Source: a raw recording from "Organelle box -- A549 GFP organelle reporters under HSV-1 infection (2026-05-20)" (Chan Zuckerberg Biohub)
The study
Live A549 human lung adenocarcinoma cells, each well carrying one GFP-tagged organelle marker, were left uninfected or given mCherry-tagged herpes simplex virus 1 (HSV-1) at MOI 3 and imaged on a spinning-disk confocal.

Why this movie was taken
It is one of 16 fields of infected well B5, part of a collection pairing organelle reporters with label-free phase; nine uninfected fields (well A5) share this marker. It was not chosen for what it shows. Top left: GFP-tagged RPL36, a ribosome marker, as a maximum projection that may not span the cells' whole depth. Top right: label-free phase, one plane. Bottom left: the virus's mCherry, which fills infected cells, one plane. Bottom right: Hoechst (DNA), one plane. There are 8 frames, at 0, 3, 6, 9, 12, 15, 18 and 21 h after virus was added; 0.349 µm per pixel. Cells can move, divide or detach unseen between frames. Fluorescence is shown with gamma 0.7 at fixed contrast, and the brightest parts can saturate. Bleaching, drift and focus are not corrected. Fields of one well may overlap and are not independent replicates.

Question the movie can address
Do the RPL36 signal, cell shape, nuclei and viral mCherry change over 21 h after virus addition, and if so when and in which cells?

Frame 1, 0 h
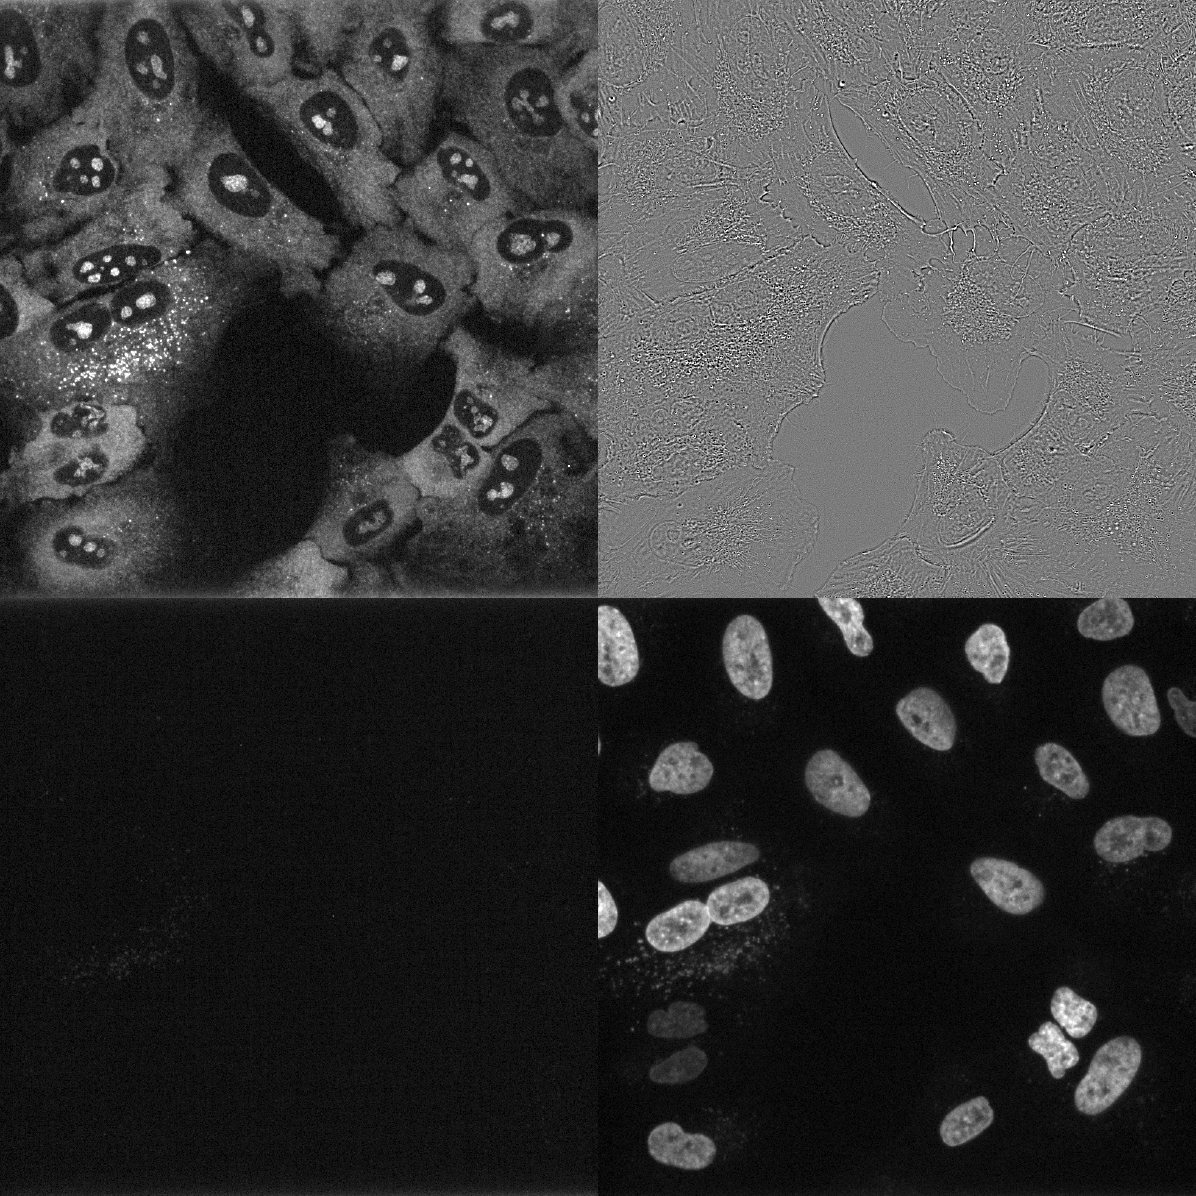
These A549 lung epithelial cells are running a normal ribosome supply line. RPL36, a large-subunit protein, is made in the cytoplasm, imported into the nucleus and built into pre-60S particles in nucleoli, then exported to work in translation. The tagged protein maps both ends of that route: it fills the cytoplasm and concentrates in one to several compact nucleoli per nucleus, while the nucleoplasm between stays dark, as expected if subunits pass through it quickly.

HSV-1 needs these ribosomes, because it brings none. In other work it shuts off host protein synthesis, builds replication compartments that displace chromatin and disrupt nucleoli, and rounds cells up. The movie can test whether RPL36 distribution, nuclei and shape change as viral mCherry appears.

At 0 h no cell shows cell-filling mCherry, so viral expression is not yet detectable. The cells lie flat with ruffled margins around an open gap, and their nuclei are mostly smooth ovals with textured chromatin. Two close pairs of small, lobed nuclei with irregular nucleoli are probably recent division products. One apparently binucleate cell is packed with perinuclear granules visible with RPL36, Hoechst and faintly mCherry, so these are probably autofluorescent lysosomes rather than ribosomes or virus.

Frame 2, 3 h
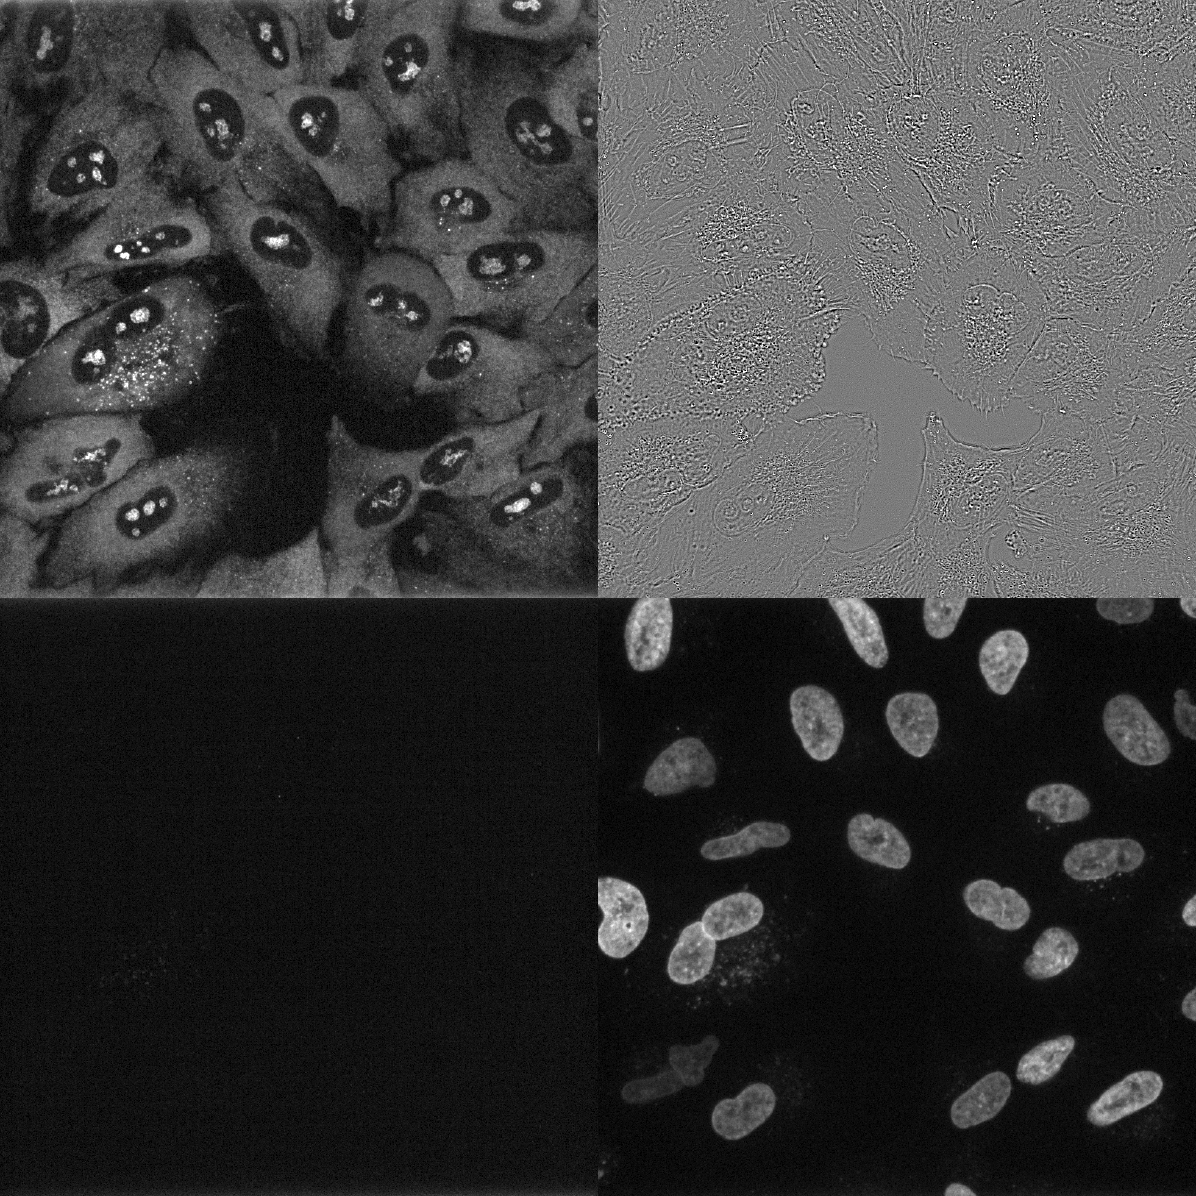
The monolayer is still behaving like healthy, motile epithelium: cells crawl and spread into the open space, closing the narrow cleft and shrinking the main gap. No cell shows cell-filling mCherry, so infection is not detectable by this reporter. At 3 h, immediate-early viral genes could already be active unseen.

Ribosome supply looks intact, with RPL36 still filling cytoplasm and concentrated in discrete nucleoli. Nucleoli vary in shape change, but their peaks now stand out more, typically about 2.8 times the surrounding cytoplasm against 1.9 at 0 h. A second infected field shows no such rise, so this cannot be read as a viral effect.

Of the two presumed sister pairs, the one beside the gap probably gave rise to separated, smoother oval nuclei, as expected when daughters rebuild their nuclei in G1, though tracking across 3 h is uncertain. The dimly Hoechst-stained pair now touches within one apparent cell, weakening my earlier reading of recent division; it may be one binucleate cell.

The granule-rich binucleate cell and a cell across the gap now have beaded margins, possibly local retraction or blebbing. Without mCherry, this cannot be assigned to virus.

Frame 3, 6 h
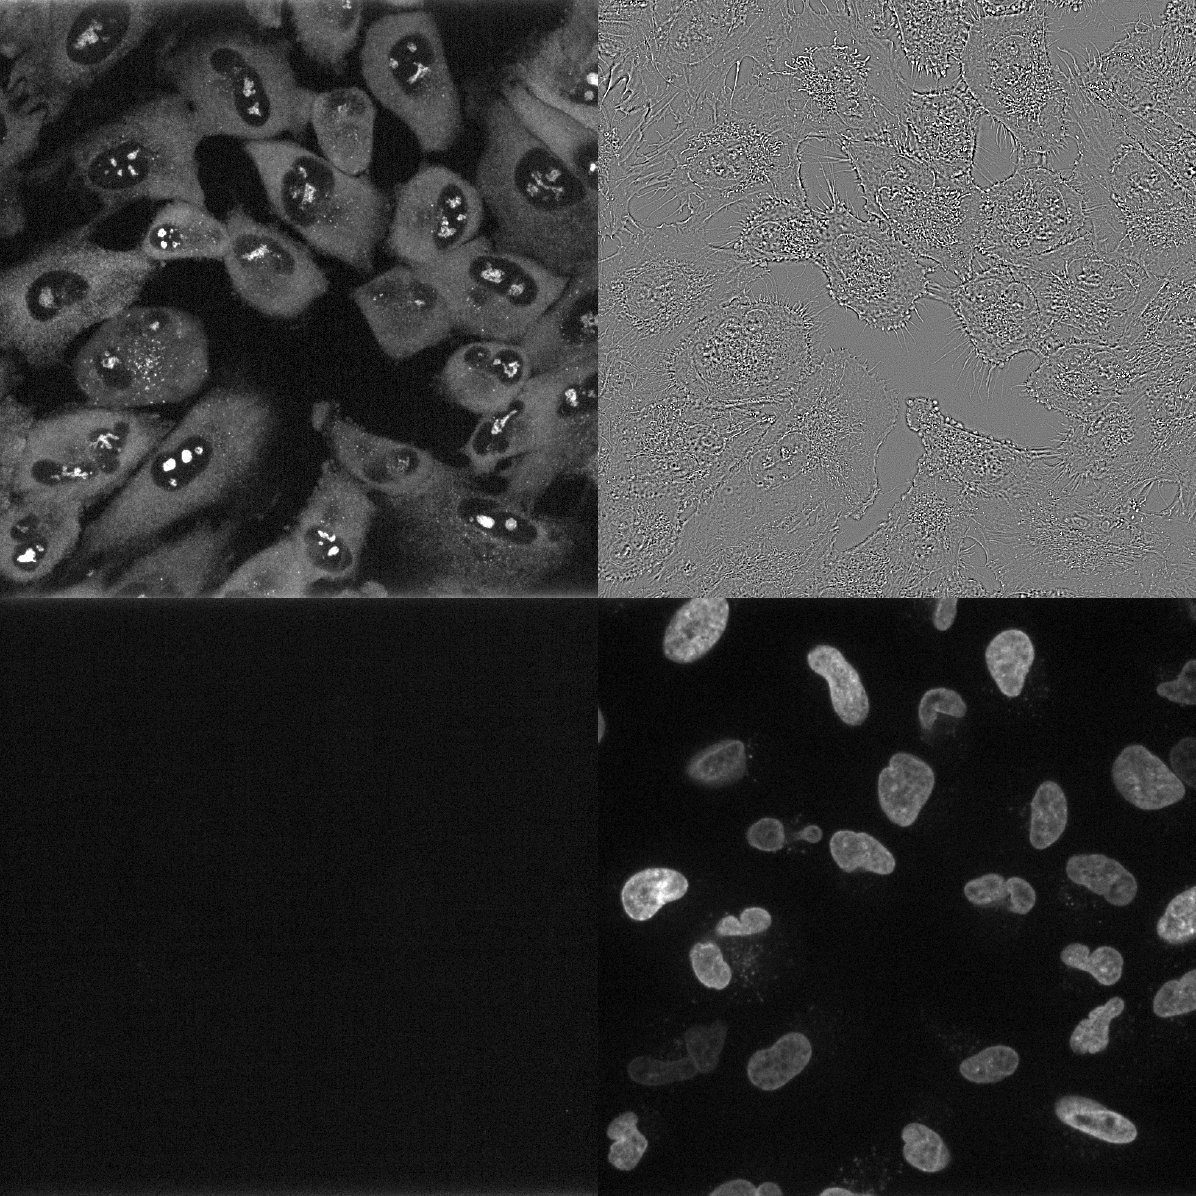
Many cells are now pulling in and losing spread area, reversing the gap closure seen by 3 h: cells cover about 69% of the field instead of 78%. New openings separate neighbours, and retracted margins bristle with fine spikes, probably retraction fibres left where the cell edge withdrew from its attachments. The granule-rich binucleate cell has shrunk markedly, so its beaded margin at 3 h was probably early retraction. The response is uneven: one cell below it still extends a broad lamella into the gap. Uninfected fields keep spreading over the same interval, and a second infected field retracts, so early viral cytopathic effect is now more likely than light stress.

Nuclei deform along with their cells: many are notched, folded or pinched into lobes, and one narrowed cell has a round nucleus plus a small satellite body. As flattening tension falls, excess nuclear envelope probably buckles.

RPL36 is bright and compact in several nucleoli, but uninfected fields contain equally bright ones. More telling, it is weak in two cells, one in the upper group and one across the gap, and in just these two mCherry rises barely above background, probably the first detectable viral expression. No cell is yet plainly filled with mCherry.

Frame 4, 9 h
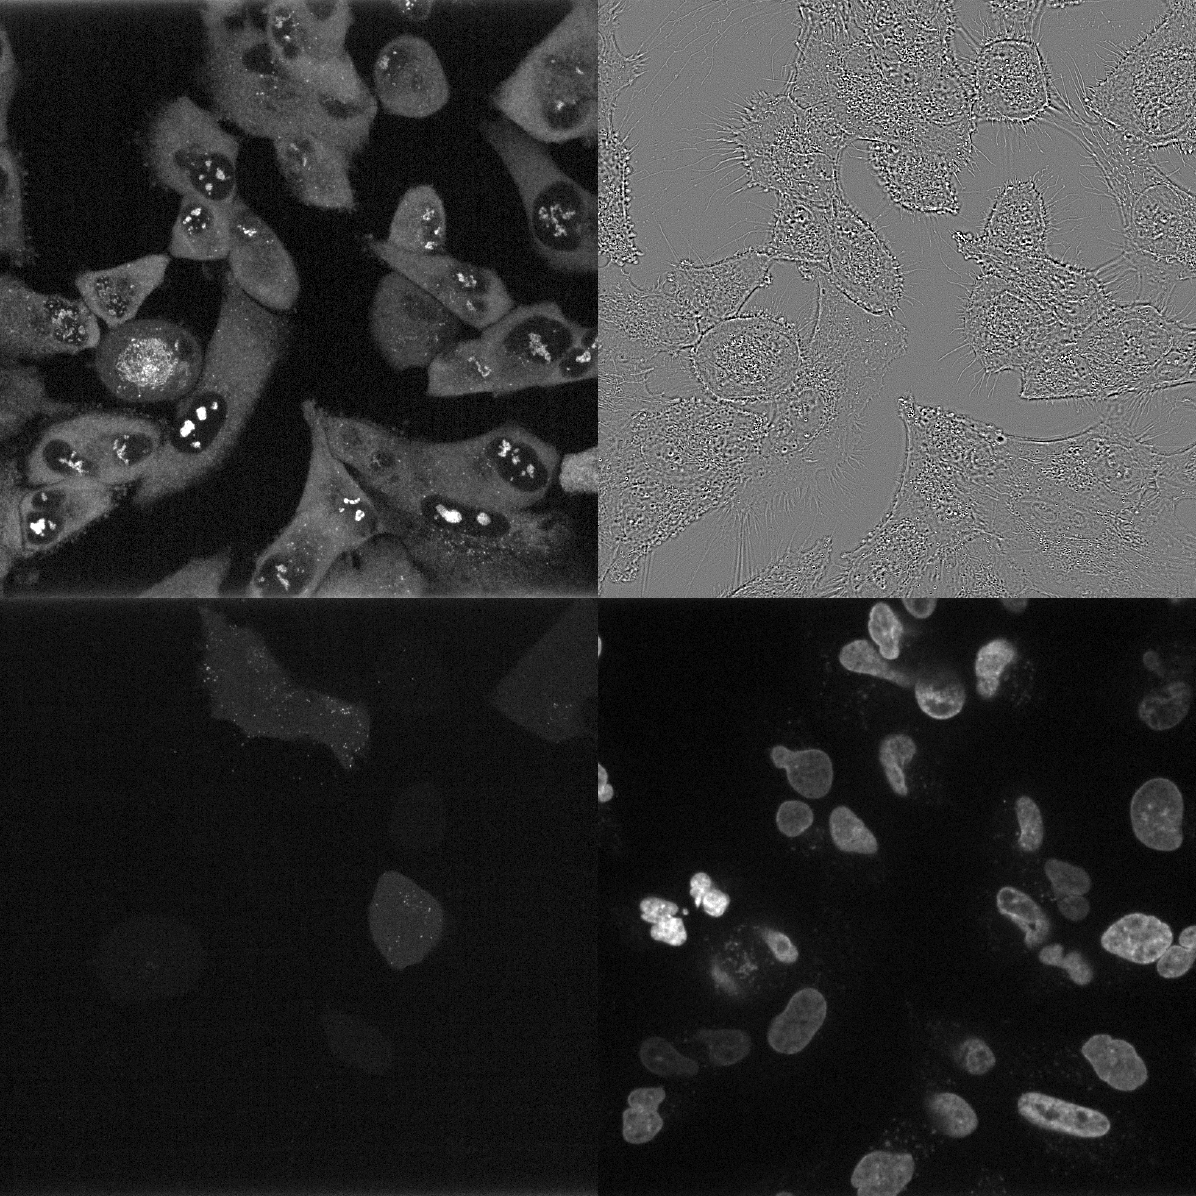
The virus now becomes plainly visible: mCherry fills a few cells, clearest in the angular upper group, one compact cell across the gap and one at the upper corner, with bright puncta inside them. It is only faint in several others, including the granule-rich cell. Expression timing is therefore uneven; in other work HSV-1 onset also varies by more than 3 h between cells (PMC5671993).

The clearest positive cells have largely lost strong nucleolar RPL36 while keeping it in the cytoplasm. By position, the compact one is probably a cell with weak nucleoli at 6 h, so that weakness now looks more like early infection than cell thickness. Its DNA lies mainly at the nuclear rim around a dimmer interior, as expected if replication compartments displace chromatin. Blocked ribosome assembly or nucleolar disruption could both explain the RPL36 loss.

Retraction has spread well beyond clearly mCherry-positive cells, and cover falls to about 54%. The granule-rich cell has rounded, with granules packed centrally and nuclei pushed aside. Beside it, a cell with one large, bright nucleus at 6 h has probably divided: two cells without visible mCherry now hold smaller, bright, lobed nuclei with many small nucleoli, like new daughters in uninfected fields. A spread mCherry-negative cell nearby keeps a smooth nucleus and intense nucleoli.

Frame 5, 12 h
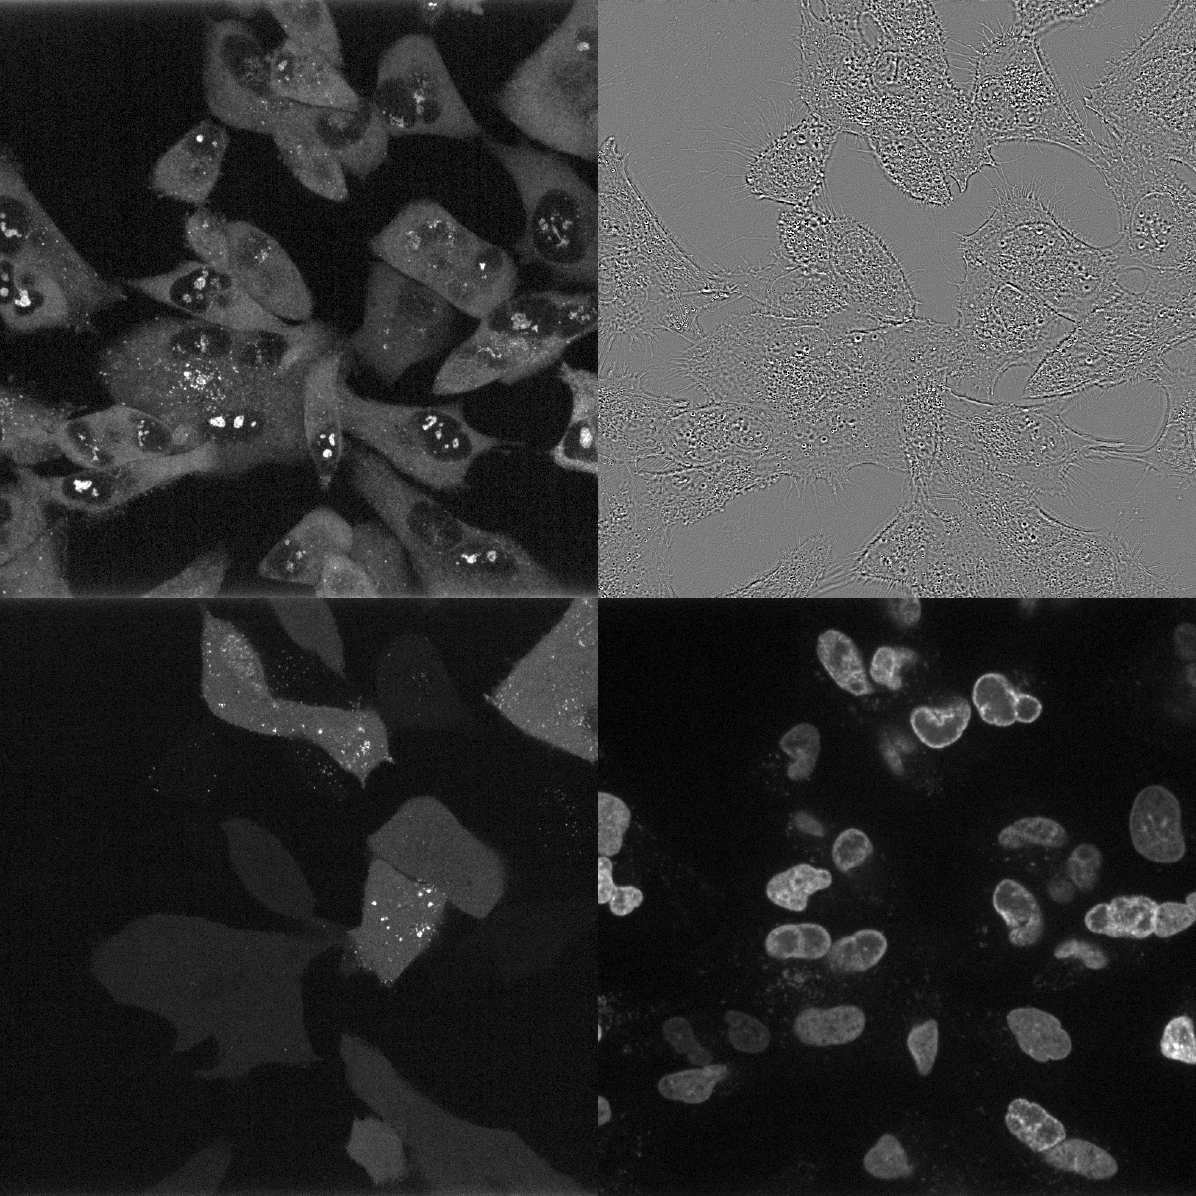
Infection is advancing unevenly as viral expression rises: mCherry strengthens in the 9 h positives and newly fills several other cells, its area growing from about 9% to 29% of the field. In the compact cell across the gap it also collects in bright clusters. Chromatin is now pressed against the envelope as sharp Hoechst rims around dim interiors in upper-group nuclei, probably by expanding replication compartments. One such cell has barely detectable mCherry, so nuclear remodelling can precede strong reporter signal.

Several mCherry-positive cells have dispersed or weak nucleolar RPL36 while keeping it in the cytoplasm, so existing ribosomes probably persist as new assembly falters. Several mCherry-negative neighbours retain compact nucleoli.

Retraction has paused rather than reversed: cells still cover only about half the field, as at 9 h, but some have spread again while others stay narrow. The rounded granule-rich cell has spread broadly despite being mCherry-positive, with divided, rim-stained nuclei, so retraction is not a one-way course in every infected cell. Its mCherry territory, even in brightness throughout, also covers a smooth nucleus with intense nucleoli, probably the spread neighbour's. With no clear boundary, overlap or virus-driven fusion are both possible.

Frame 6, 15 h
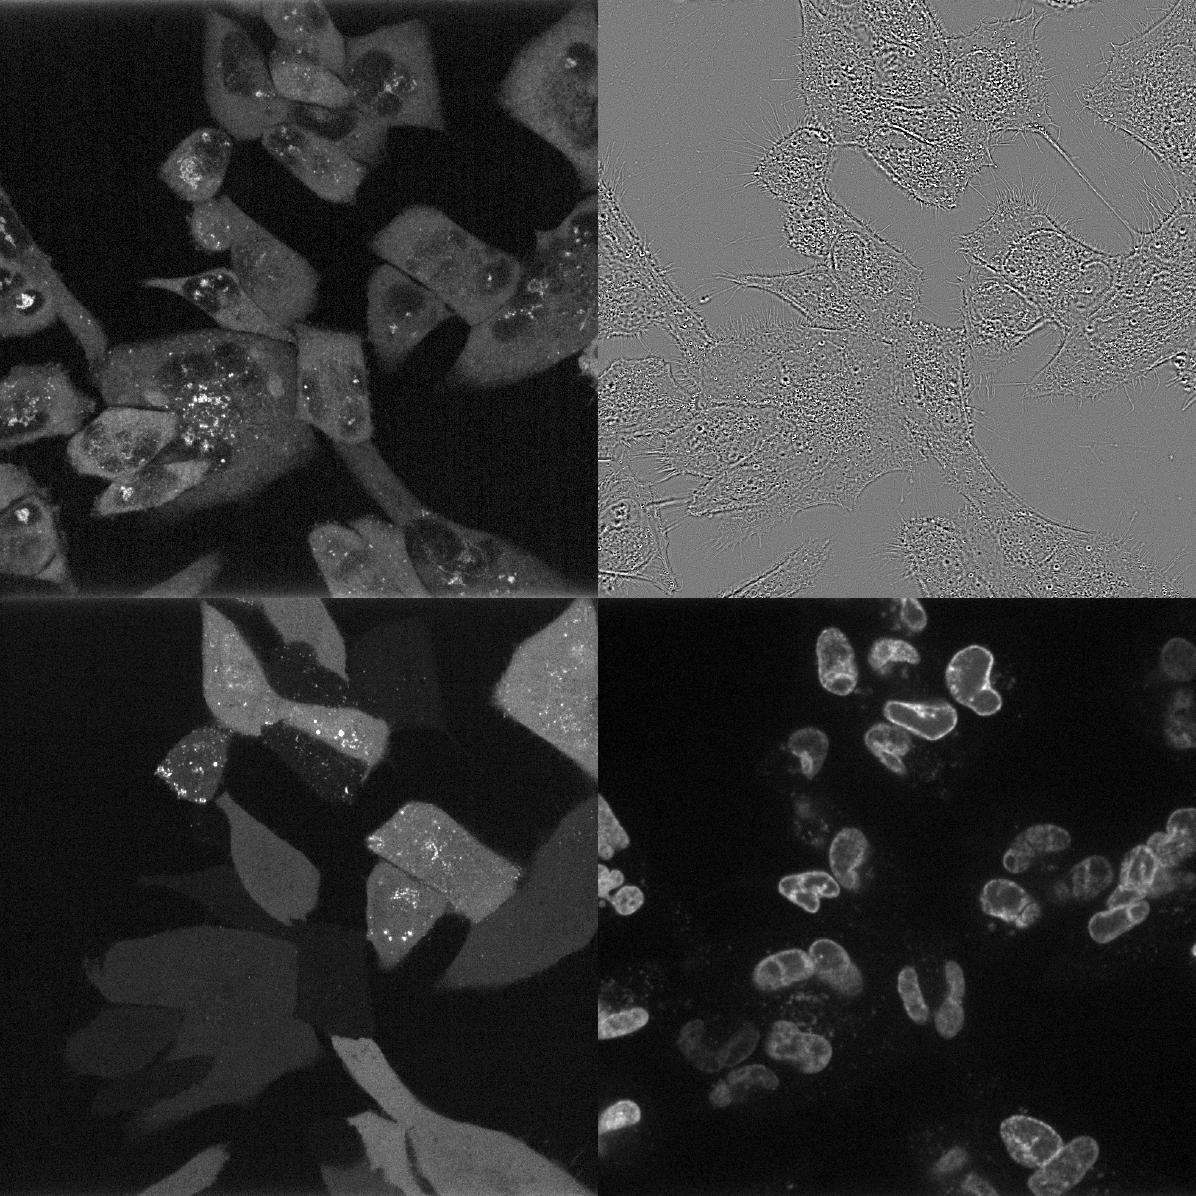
Infection has now reached most cells, and host ribosome production is faltering with it. mCherry strengthens in earlier positives and newly fills cells at the left, centre and right. In many of them, chromatin outlines the nuclear rim or thin partitions around dim interiors, as expected if replication compartments enlarge and coalesce. Intense nucleolar RPL36 now survives in only a few cells, mainly at the left edge, while cytoplasmic RPL36 persists, so translation capacity probably outlasts new subunit assembly.

The granule-rich territory now looks more like a fused cell than an overlap: the spread neighbour's probable nucleus has lost its intense nucleoli and lies beside the shared granules, and mCherry remains even across the territory. At the right, several nuclei crowd within one continuous mCherry territory, and a polygonal central cell contains two elongated nuclei where two cells lay before. Virus-driven fusion is plausible, but migration, overlap or, centrally, division could contribute.

The small angular cell just below the upper group switches on abruptly and already carries bright mCherry clusters, as do the pair across the gap. These could be viral protein assemblies or material accumulating in lysosomes. A long tether beside the upper group marks continuing local retraction; cells are not uniformly rounding.

